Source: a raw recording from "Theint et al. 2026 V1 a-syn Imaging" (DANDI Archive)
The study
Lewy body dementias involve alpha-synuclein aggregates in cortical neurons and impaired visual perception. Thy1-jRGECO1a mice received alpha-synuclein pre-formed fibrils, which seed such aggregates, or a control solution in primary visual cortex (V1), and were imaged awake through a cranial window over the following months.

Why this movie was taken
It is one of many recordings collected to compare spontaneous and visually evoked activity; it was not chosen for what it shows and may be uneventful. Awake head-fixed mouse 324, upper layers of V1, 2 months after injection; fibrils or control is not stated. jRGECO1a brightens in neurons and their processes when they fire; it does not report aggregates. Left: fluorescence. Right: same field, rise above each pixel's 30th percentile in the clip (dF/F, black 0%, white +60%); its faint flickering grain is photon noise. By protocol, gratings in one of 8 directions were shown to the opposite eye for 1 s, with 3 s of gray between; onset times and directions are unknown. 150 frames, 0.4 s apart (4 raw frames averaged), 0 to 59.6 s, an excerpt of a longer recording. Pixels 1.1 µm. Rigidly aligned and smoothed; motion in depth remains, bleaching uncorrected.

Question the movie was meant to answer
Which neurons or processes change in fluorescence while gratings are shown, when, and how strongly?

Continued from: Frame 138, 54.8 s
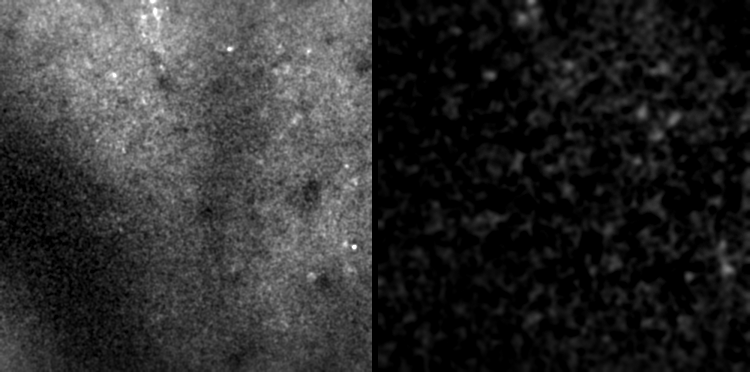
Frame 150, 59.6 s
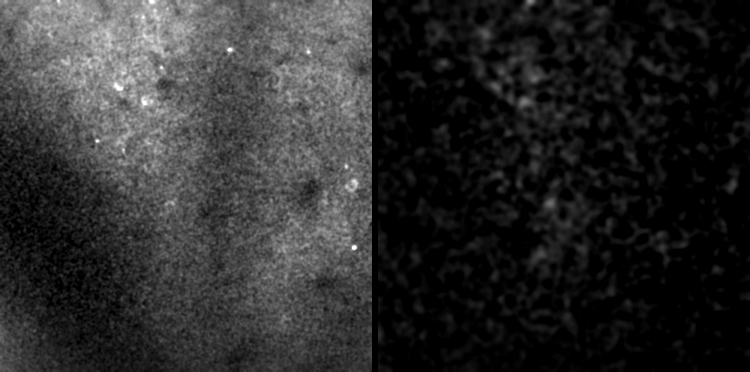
V1 ends the clip with firing in separate small groups of cells, a near-silence and one more neuropil wave. At 55.2 s two neighbours beside the lower gap, opposite the flank, rise to about 55% and a cell beside the upper gap to about 45%, while the neuropil is low. By 55.6 s nearly all activity is gone, as calcium clearance allows, although the margin soma has also disappeared from view, so the plane has probably moved as well.

By 57.2 s a soma near the upper flank reaches at least 60%, a ring-like cell at the opposite upper margin rises more modestly, and the neuropil is brightening. At 57.6 s the flank soma halves while its neighbour climbs to nearly 60%, so the two fire in succession rather than as a unit. Both are near baseline by 58.0 s, which is not too fast for clearance in this mouse line. The neuropil peaks then, at about 8% and 4 s after 54.0 s, and wanes by 59.6 s. This supports the rhythm, but cells again precede the neuropil's peak, so no fixed order holds.

Overall, the neuropil's roughly 4 s rhythm is a probable grating response, since the clip shows a wave in every cycle. Without onset times and a motion control, no single cell's response can be confirmed as visually evoked.

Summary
Excitatory neurons in this awake V1 fire in sparse bursts within a felt of dendrites and axons. Spiking admits calcium, which brightens jRGECO1a until the calcium is cleared; in this mouse line the signal halves in roughly 0.1–0.2 s [PMC6181368], so most bursts last one or two frames. Activity passed between small groups rather than holding one pattern. Two flank-side cells reached at least 60% at 2.8 s, a flank-side cluster peaked at 15.2 s, and pairs on both sides rose at 32.4 s. One soma at the margin opposite the flank fired at 6.0, 22.0, 28.0, 38.4, 44.4–48.4 and 52.8–53.2 s. A neighbour joined it strongly only at 44.4–46.4 s.

Neuropil rose in every 4 s cycle, near 2, 6, 10, 14, 18, 22, 26, 30, 34, 38, 42, 46, 50, 54 and 58 s, by about 4% (10 s) to 13% (46 and 54 s), with near-silence often between. Extra rises came at 32.4, 44.8 and 53.2 s. No fixed order linked neuropil and cells. Depth motion repeatedly swapped visible structures, so several apparent onsets and silences are uncertain.

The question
The movie answers partly. It shows which elements changed, when and roughly how strongly, but not which grating caused what. The neuropil rhythm is very probably visually driven: the 4 s period carries about a third of the variance of the field's mean fluorescence. It is equally clear in a grating recording of this mouse a month earlier and absent from that mouse's recording before a black screen. It is weak in one other mouse viewing gratings, so it is not universal. The rise scales with local label, unlike stray screen light. Changes in visible structure do not follow the period clearly, so depth motion is an unlikely sole cause, though stimulus-locked arousal is not excluded. Scattered compact elements, some ring-shaped somata, reached at least 60%, where the display saturates, so true peaks are unknown. The margin soma is the most convincing cell. Three of its bursts (6.0, 22.0, 38.4 s) coincide with neuropil peaks 16 s apart, but those at 28.0 s and from 44.4 s start off the rhythm. No soma was shown to respond in every cycle. Onset times, directions and motion traces are needed.

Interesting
1. Neuropil recurs every 4 s while individual cells vary. In other V1 recordings, neuropil also responds to gratings more reliably than neighbouring somata [PMC5519560]. Many fine processes may share visual input, with direction preference, threshold or inhibition deciding which cells spike. I am confident of the rhythm, fairly confident of visual drive. Aligning traces to grating onset and direction, with pupil, running and depth tracking, would test this.

2. The margin soma's first, second and fourth bursts are 16 s, or four gratings, apart. It may prefer certain gratings, but the order of directions is unknown and its other bursts do not fit, so this is a guess. It fired with its neighbour at 44.4–44.8 s, then without it at 47.2–48.4 s, so they are not a fixed ensemble. Longer recordings could compare their tuning and trial-to-trial correlations.

3. At least two sharp puncta stay bright at the same sites from 0 to 59.6 s while nearby rings come and go. They are probably lysosomal sensor, which is known in these mice [PMC6181368], or lipofuscin, but their identity is uncertain; nothing here shows they are alpha-synuclein. Spectral imaging, unlabelled littermates, and matched histology for LAMP1 and phosphorylated alpha-synuclein would distinguish these.

